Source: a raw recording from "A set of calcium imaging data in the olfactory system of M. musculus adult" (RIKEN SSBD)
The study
The authors use in vivo two-photon GCaMP imaging at several levels of the olfactory system (sensory neuron cell bodies, their axon terminals in glomeruli, mitral/tufted cells) to compare activity during nasal airflow and during odors at several dilutions.

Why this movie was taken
It is the blank (no odor) trial, inferred from the file name, of a concentration series with valeraldehyde and benzaldehyde. The mouse is alive and tracheotomized, with artificial sniffing at one cycle per 0.6 s (inferred). GCaMP3 (brighter when calcium rises) is imaged in olfactory bulb mitral/tufted cells, inferred to be their dendrites in glomeruli. Both panels show the same 509 x 24 µm strip, 0.66 µm per pixel. Top: gray fluorescence, lightly smoothed. Bottom: dF/F against the mean of 48-53 s, blurred; black no change, red +30%, yellow +80%, white +150% or more, blue -25%, cyan -50%. The 207 frames are 0.106 s apart, each the mean of 3 scans, covering 48.0-69.8 s of a 73 s recording. Stimulus times are not recorded; odor onset in the odor trials is put at about 55 s (inferred). There is no motion or bleaching correction, and the detector offset is not subtracted.

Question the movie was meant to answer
Without odor, does the signal change over time or with the sniff cycle, and if so where in the strip?

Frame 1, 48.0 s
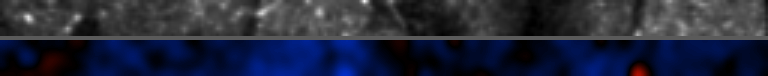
Mitral and tufted cells, the output neurons of the olfactory bulb, probably fill this strip with their dendritic tufts. Patches of fine, mottled GCaMP3 neuropil, separated by darker gaps, fit several neighbouring glomeruli with vessels or unlabelled cells between them. In each glomerulus, axons of sensory neurons sharing one receptor release glutamate onto the tufts, while local interneurons restrain both sides. Calcium enters the dendrites through glutamate receptors and voltage-gated channels, so GCaMP3 reports synaptic drive and spiking, smoothed by its slow decay.

Each artificial sniff draws air over the nose about every 0.6 s. Other work shows that some sensory neurons respond to airflow pressure itself, so clean air could entrain some glomeruli. This blank trial tests that, and how steady the tufts are without odor.

At 48.0 s most of the tufts sit modestly below their own 48-53 s mean, most clearly across the bright neuropil left of centre. This may be a trough between sniff-driven calcium rises, though one frame cannot separate that from slow drift. One small spot stands well above its mean beside the dark gap bordering the rightmost patch, perhaps an active process or juxtaglomerular cell; slight tissue movement at this sharp edge could also produce it.

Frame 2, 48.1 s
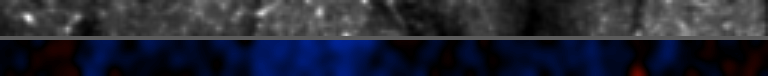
The tufts are no longer uniformly low. Over 0.1 s, the rightmost patch returns to about its own mean and the left end does too, while the bright neuropil left of centre stays over a tenth below its mean as a block with a fairly sharp left edge. A deficit that follows a patch of neuropil is what one glomerulus would give, because its tufts share one set of sensory axons and can sit at a different sniff phase or level of drive from their neighbours. The recovery elsewhere is small, within what frame-to-frame noise or a slight focus shift could produce, so it is not yet a sniff response.

The small spot beside the dark gap has shrunk and dimmed, from about 20% above its mean to about 12% at its centre. GCaMP3 fluorescence halved in about 0.19 s after brief spike trains in cortical slices (PMC3465963), so this loss is not clearly too quick for a decaying calcium transient in the process or cell suggested earlier; slight tissue movement at the edge of the gap remains possible.

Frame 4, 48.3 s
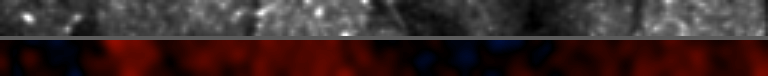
The tufts rise together over about 0.2 s, probably as a volley of sensory input depolarizes mitral and tufted dendrites and lets calcium in. The bright neuropil left of centre swings furthest, from roughly a tenth below its mean to about a tenth above. It passes through its mean at 48.2 s, when the neuropil to its left is already raised, so its tufts may be driven slightly later, or may simply have started from a deeper trough. That it again changes as a block supports its being one glomerulus.

The rightmost patch also rises modestly, while the dim tissue between stays near its mean, perhaps because it holds few labelled dendrites; unsubtracted detector offset would also shrink its change. Fine processes hold their positions, which argues against sideways movement, though not against a shift in focus.

The rise makes the earlier sniff-trough reading more plausible. Entrainment would predict a repeat about 0.6 s later.

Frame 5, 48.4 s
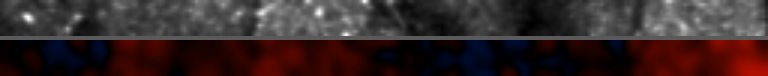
The rightmost patch now takes over as the most active neuropil. Its tufts climb from about 7% to about 12% above their mean in 0.1 s, and to about 17% at the far end, while the block left of centre stays near its raised level and the neuropil to its left starts to fade. The sharp rise begins at the dark gap bordering the patch, as expected if a separate glomerulus, or more than one, lies beyond it.

The tufts on the two sides therefore peak at different moments. In other work, mitral and tufted cells of different glomeruli prefer different sniff phases, set by the timing of sensory input and by local inhibition, and that is probably the cause here. The fine processes brighten without moving sideways, though a focus shift or tilt that is greatest toward this end could also produce the gradient. If the lag is real, the same order should return with the next sniff.

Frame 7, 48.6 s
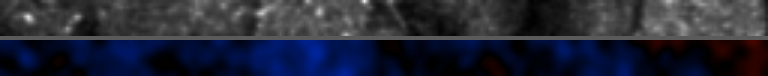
The tufts fall back toward a trough, the second half of a cycle that began with the low at 48.0 s. Most of the neuropil drops below its mean within 0.2 s, and the block left of centre again goes deepest, from about a tenth above to a tenth or more below. The rightmost patch falls later: still raised when the left block has already gone negative, it is only now near its mean, with its far end last to fade. So the left-before-right order holds on the way down too.

A trough about 0.6 s after the first matches one sniff and strengthens entrainment: sensory drive probably wanes between inhalations while local inhibition helps quiet the dendrites. One cycle is not proof. The fall, about 20% over 0.2-0.3 s, is quick but not beyond GCaMP3, whose fluorescence halved in about 0.19 s in cortical slices (PMC3465963). Processes hold their positions sideways, but a rhythmic focus shift, from breathing through the tracheotomy for example, could contribute. Breathing need not follow the sniff rhythm, so timing over many cycles would help separate them.

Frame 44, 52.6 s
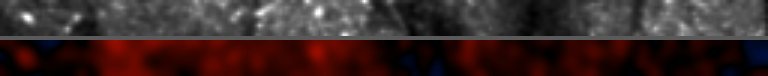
The tufts have kept cycling for four more seconds, with no obvious drift in overall brightness or layout. The block left of centre dips once per sniff, six times between 48.6 and 52.2 s, then climbs from over a tenth below its mean to about a tenth above by 52.6 s. Such regular timing favours entrainment by airflow over noise, probably through pressure-sensitive sensory neurons, although ventilation or breathing locked to the same rhythm is not excluded.

The glomeruli also differ in phase. At 52.3 s the block is still low while the neuropil to its left is near its mean, but over these sniffs that lead averages only about 0.01-0.02 s. The dim end at the far left and the neuropil just before the dark gap lead the block more, by about 0.04-0.07 s, as expected if each glomerulus receives its input at its own moment.

The rightmost patch does not keep the order. It peaks with some sniffs, near 49.6, 50.8 and 51.4 s, but stays below its mean through others, so the earlier left-before-right sequence was not a fixed phase preference. Its input may vary between sniffs, or slow spontaneous activity or focus shifts may dominate this end.

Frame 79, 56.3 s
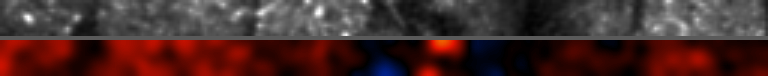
A new drive now rides on the sniff rhythm. The left-end tufts start to rise at about 55.5 s, pause, then jump at 55.9 s to about 24% above their mean at 56.0 s, or about 30% at the extreme edge, where their usual sniff peaks are under 5%. Two small spots in the dim tissue beyond the block start with them, at 55.4-55.5 s, and then swing between roughly 20 and 55% (upper) and 10 and 35% (lower), perhaps from calcium in juxtaglomerular processes. The left neighbour of the block joins one sniff later, peaking at 20%, about twice its usual height, and the rightmost patch reaches 16%.

The block does the opposite at first. It misses its peak at 55.5 s, staying just below its mean, and then reaches its deepest trough so far, about 18% below, at 55.8 s, before cycling on. Lateral inhibition recruited by the neighbours could do this, as could a brief loss of airflow drive.

A lowered spot lies near the raised pair, so a local focus change may contribute there, but the left end keeps its layout and position. The onset matches the time at which odor trials of this series begin to respond at the same end, 55.1-55.6 s, so a valve-related airflow change or trace odor is the likeliest cause.

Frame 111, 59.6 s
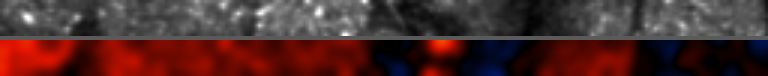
The tufts keep cycling around an altered local baseline. The left end never falls to its mean, staying about 8% up at the 59.4 s trough and climbing to about 25-30% at the peaks, so its sniff-rate swing is now roughly three times its earlier size. Stronger excitatory drive gated by each sniff, with some calcium carried over between sniffs, would give both.

The change is broader than the left end. The left neighbour of the block peaks near 20%, about two to three times its earlier height, and no longer dips below its mean. The neuropil just before the dark gap peaks higher, 18% at 57.3 s, and the rightmost patch rises to 24% at 56.8 s, its highest yet, then subsides by about 58 s. The block changes least, still swinging from about a tenth below its mean to over a tenth above. Unequal recruitment fits several glomeruli with different sensitivities to one stimulus.

The rightmost patch is raised at 59.0 s but not one sniff later, although the neuropil just across the dark gap recovers on time. This supports separate glomeruli with different inputs, or focus shifts affecting one side more.

The two spots persist and follow the sniffs, nearly reaching their means at the 59.4 s trough, so their calcium is rhythmic rather than steady. Lowered tissue beside them keeps a local focus change possible there.

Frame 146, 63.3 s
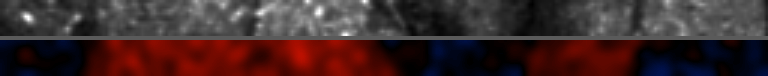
The extra drive is withdrawn while the sniff rhythm carries on. The left-end tufts still peak at about 24% at 60.9 s, fade from 61.1 s, and are at their mean by 61.8 s, after which they sit about 2% below it. The two spots in the dim tissue fade with them. The onset and this offset together span about 6 s, close to the response window of odor trials in this series, and the left end keeps its texture and position throughout. A stimulus-linked change, from airflow switching or trace odor, is therefore likelier than a focus shift that came and went, although the dim tissue alone might have shifted.

The block left of centre now rises as the left end falls. Its peaks grow to 20-24% between 61.5 and 62.7 s, and its troughs at 61.9 and 62.4 s barely pass its mean, so it averages about 11% up. Release from lateral inhibition, or a rebound of its own drive, could produce this. By 63.0 s it again dips below its mean, on the sniff rhythm.

The rightmost patch rises to 17% at 61.3-61.5 s and again at 63.0-63.1 s, while the block is low, then falls as the block peaks. Its timing against the block keeps changing, so this is not evidence of a fixed earlier phase.

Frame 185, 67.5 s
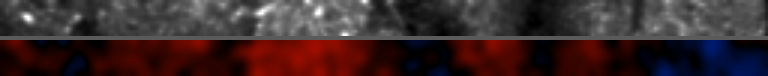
The tufts cycle with the sniff near their original baseline: the left end stays close to its mean and the two spots have not returned. The block left of centre is low again at 67.3 s, seven sniff periods after its 63.0 s trough, so the rhythm has held for nearly 20 s without odor.

This block now stands out from its left neighbour, rising about 15-17% at 66.9 and 67.5 s while that neuropil, equally raised at 63.3 s, gains only 6-7%. It also stays raised at 67.0 s when its neighbour is near its mean, yet does not recover later. The lead of the left neighbour is thus too small to show in every sniff, whereas the left end and the neuropil before the dark gap still run ahead of the block by about 0.04-0.07 s. Stable leads of this kind fit the glomerulus-specific, airflow-driven oscillations reported in mitral and tufted cells (PMC12506969).

The rightmost patch loses signal in bouts, to about 16% below its mean at 64.2-64.3 s and 10% below at 66.9-67.0 s, with a recovery to 6% above at 65.7 s between them. It wanders rather than bleaching away. The dim central tissue shows a single rise, about 11% at 67.4 s, far above its responses to the preceding sniffs; intermittent input could explain it, as could a local focus shift.

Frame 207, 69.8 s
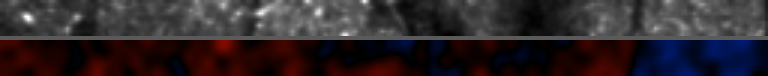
The tufts complete their last sniff cycles of the trial, and the block left of centre reaches its trough at 69.6 s, about four sniff periods after the 67.3 s low. The rhythm therefore spans the whole blank trial at one dip per 0.6 s, as airflow-driven sensory input would predict.

The block is raised by 14% at 69.3 s and stays up at 69.4 s while most other neuropil fades, then drops to a tenth below its mean by 69.6 s. This later fall, also seen at 67.0 s, suggests drive that outlasts its neighbours', or weaker inhibition. By 69.8 s the block and its left neighbour are both back just above their means. The fall of about 20% in 0.2 s is quick but within reach of GCaMP3, and the block's bright and dim structures rise and fall in proportion without moving, as calcium would make them do; a small focus contribution is not excluded.

The rightmost patch reaches its lowest point of the movie, about 18% below its mean, at 67.9 s, returns to its mean by 68.3-68.8 s, and then sinks to about a tenth below at 69.6-69.7 s while neuropil just across the dark gap recovers. The sharp border fits a separate glomerulus whose drive waxes and wanes on its own slow schedule. Bleaching would not reverse within half a second, though local focus changes remain possible.

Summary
Mitral and tufted dendrites in glomeruli receive glutamate from sensory axons, under restraint from local interneurons, and GCaMP3 reports the resulting calcium. Without odor, most of the tufts rose and fell once every 0.60 s from 48.0 to 69.8 s, as airflow-sensitive sensory input would predict. The block left of centre swung furthest, usually about a tenth each way. The left end led it by about 0.06 s, the neuropil before the dark gap by about 0.04 s, and its left neighbour by only about 0.01 s. The rightmost patch followed the sniff weakly and wandered on slower, irregular timing.

On this rhythm rode one slower event. The left-end tufts were near baseline until about 55.4 s, then averaged 17-21% up with sniff peaks of about 25-30%, and were back at baseline by 61.8 s. The left neighbour and two spots in the dim tissue rose with them, and the rightmost patch rose until about 58 s. The block missed one peak at the onset and was raised by about 11% just after the offset.

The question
Largely answered. The signal changes with the sniff cycle nearly everywhere, most strongly in the block left of centre, then in its left neighbour and the neuropil before the dark gap, more weakly at the left end and in the dim tissue, and least reliably in the rightmost patch.

It also changes over time. From about 55.5 to 61.8 s the left end, the left neighbour and the two spots are raised. The block is low at 55.5-55.8 s and high at about 61.5-62.8 s. The rightmost patch is high at 56-58 and 61.3-61.5 s, and low at 64.2-64.3 and 67.7-68.0 s, with a sharp border at the dark gap.

Sideways movement was under half a micrometre, and most tissue kept its texture, so motion explains little of this; small focus shifts are not excluded, mainly in the dim tissue and rightmost patch. The cause is not settled, because there is no sniff or valve trace and this is a single trial.

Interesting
1. The left-end tufts responded for about 6 s in a blank. In four odor trials of the series the same tufts start at 55.1-55.6 s and reach over 70%, and in three of them the response ends at about 61-62 s. A stimulus link is therefore likely. The pattern is not simply weak valeraldehyde: at 1:8100 and 1:2700 the neuropil before the dark gap responds strongly and the left neighbour is lowered, whereas here the left neighbour rises and that neuropil gains little. Residue of another odor, or a valve-related airflow change, are both open. Repeated blanks with clean tubing, valve-only switching and a photoionization detector would test this.

2. The episode seems to engage inhibition. The left end kept its sniff-rate peaks, about three times larger than before, then sat about 2% below its mean at 62-64 s, a dip that is deeper after three of the odor trials. The block dropped at the onset and rose after the offset. Sniff-gated drive with lateral inhibition and later release would fit. Confidence is moderate for the gating and low for the inhibition. Vary the sniff rate, stop airflow, and block GABA receptors locally.

3. The rightmost patch fluctuated on its own schedule, dropping by up to 18% and recovering within half a second, while neuropil across the gap followed the sniff. A separate glomerulus with unsteady, weakly airflow-locked drive is one reading; other work finds airflow responses in only about half of glomeruli (PMC13116878). Confidence is low to moderate, as focus changes could contribute. Image with a calcium-insensitive reference fluorophore and volumetric scanning, without airflow as a control.

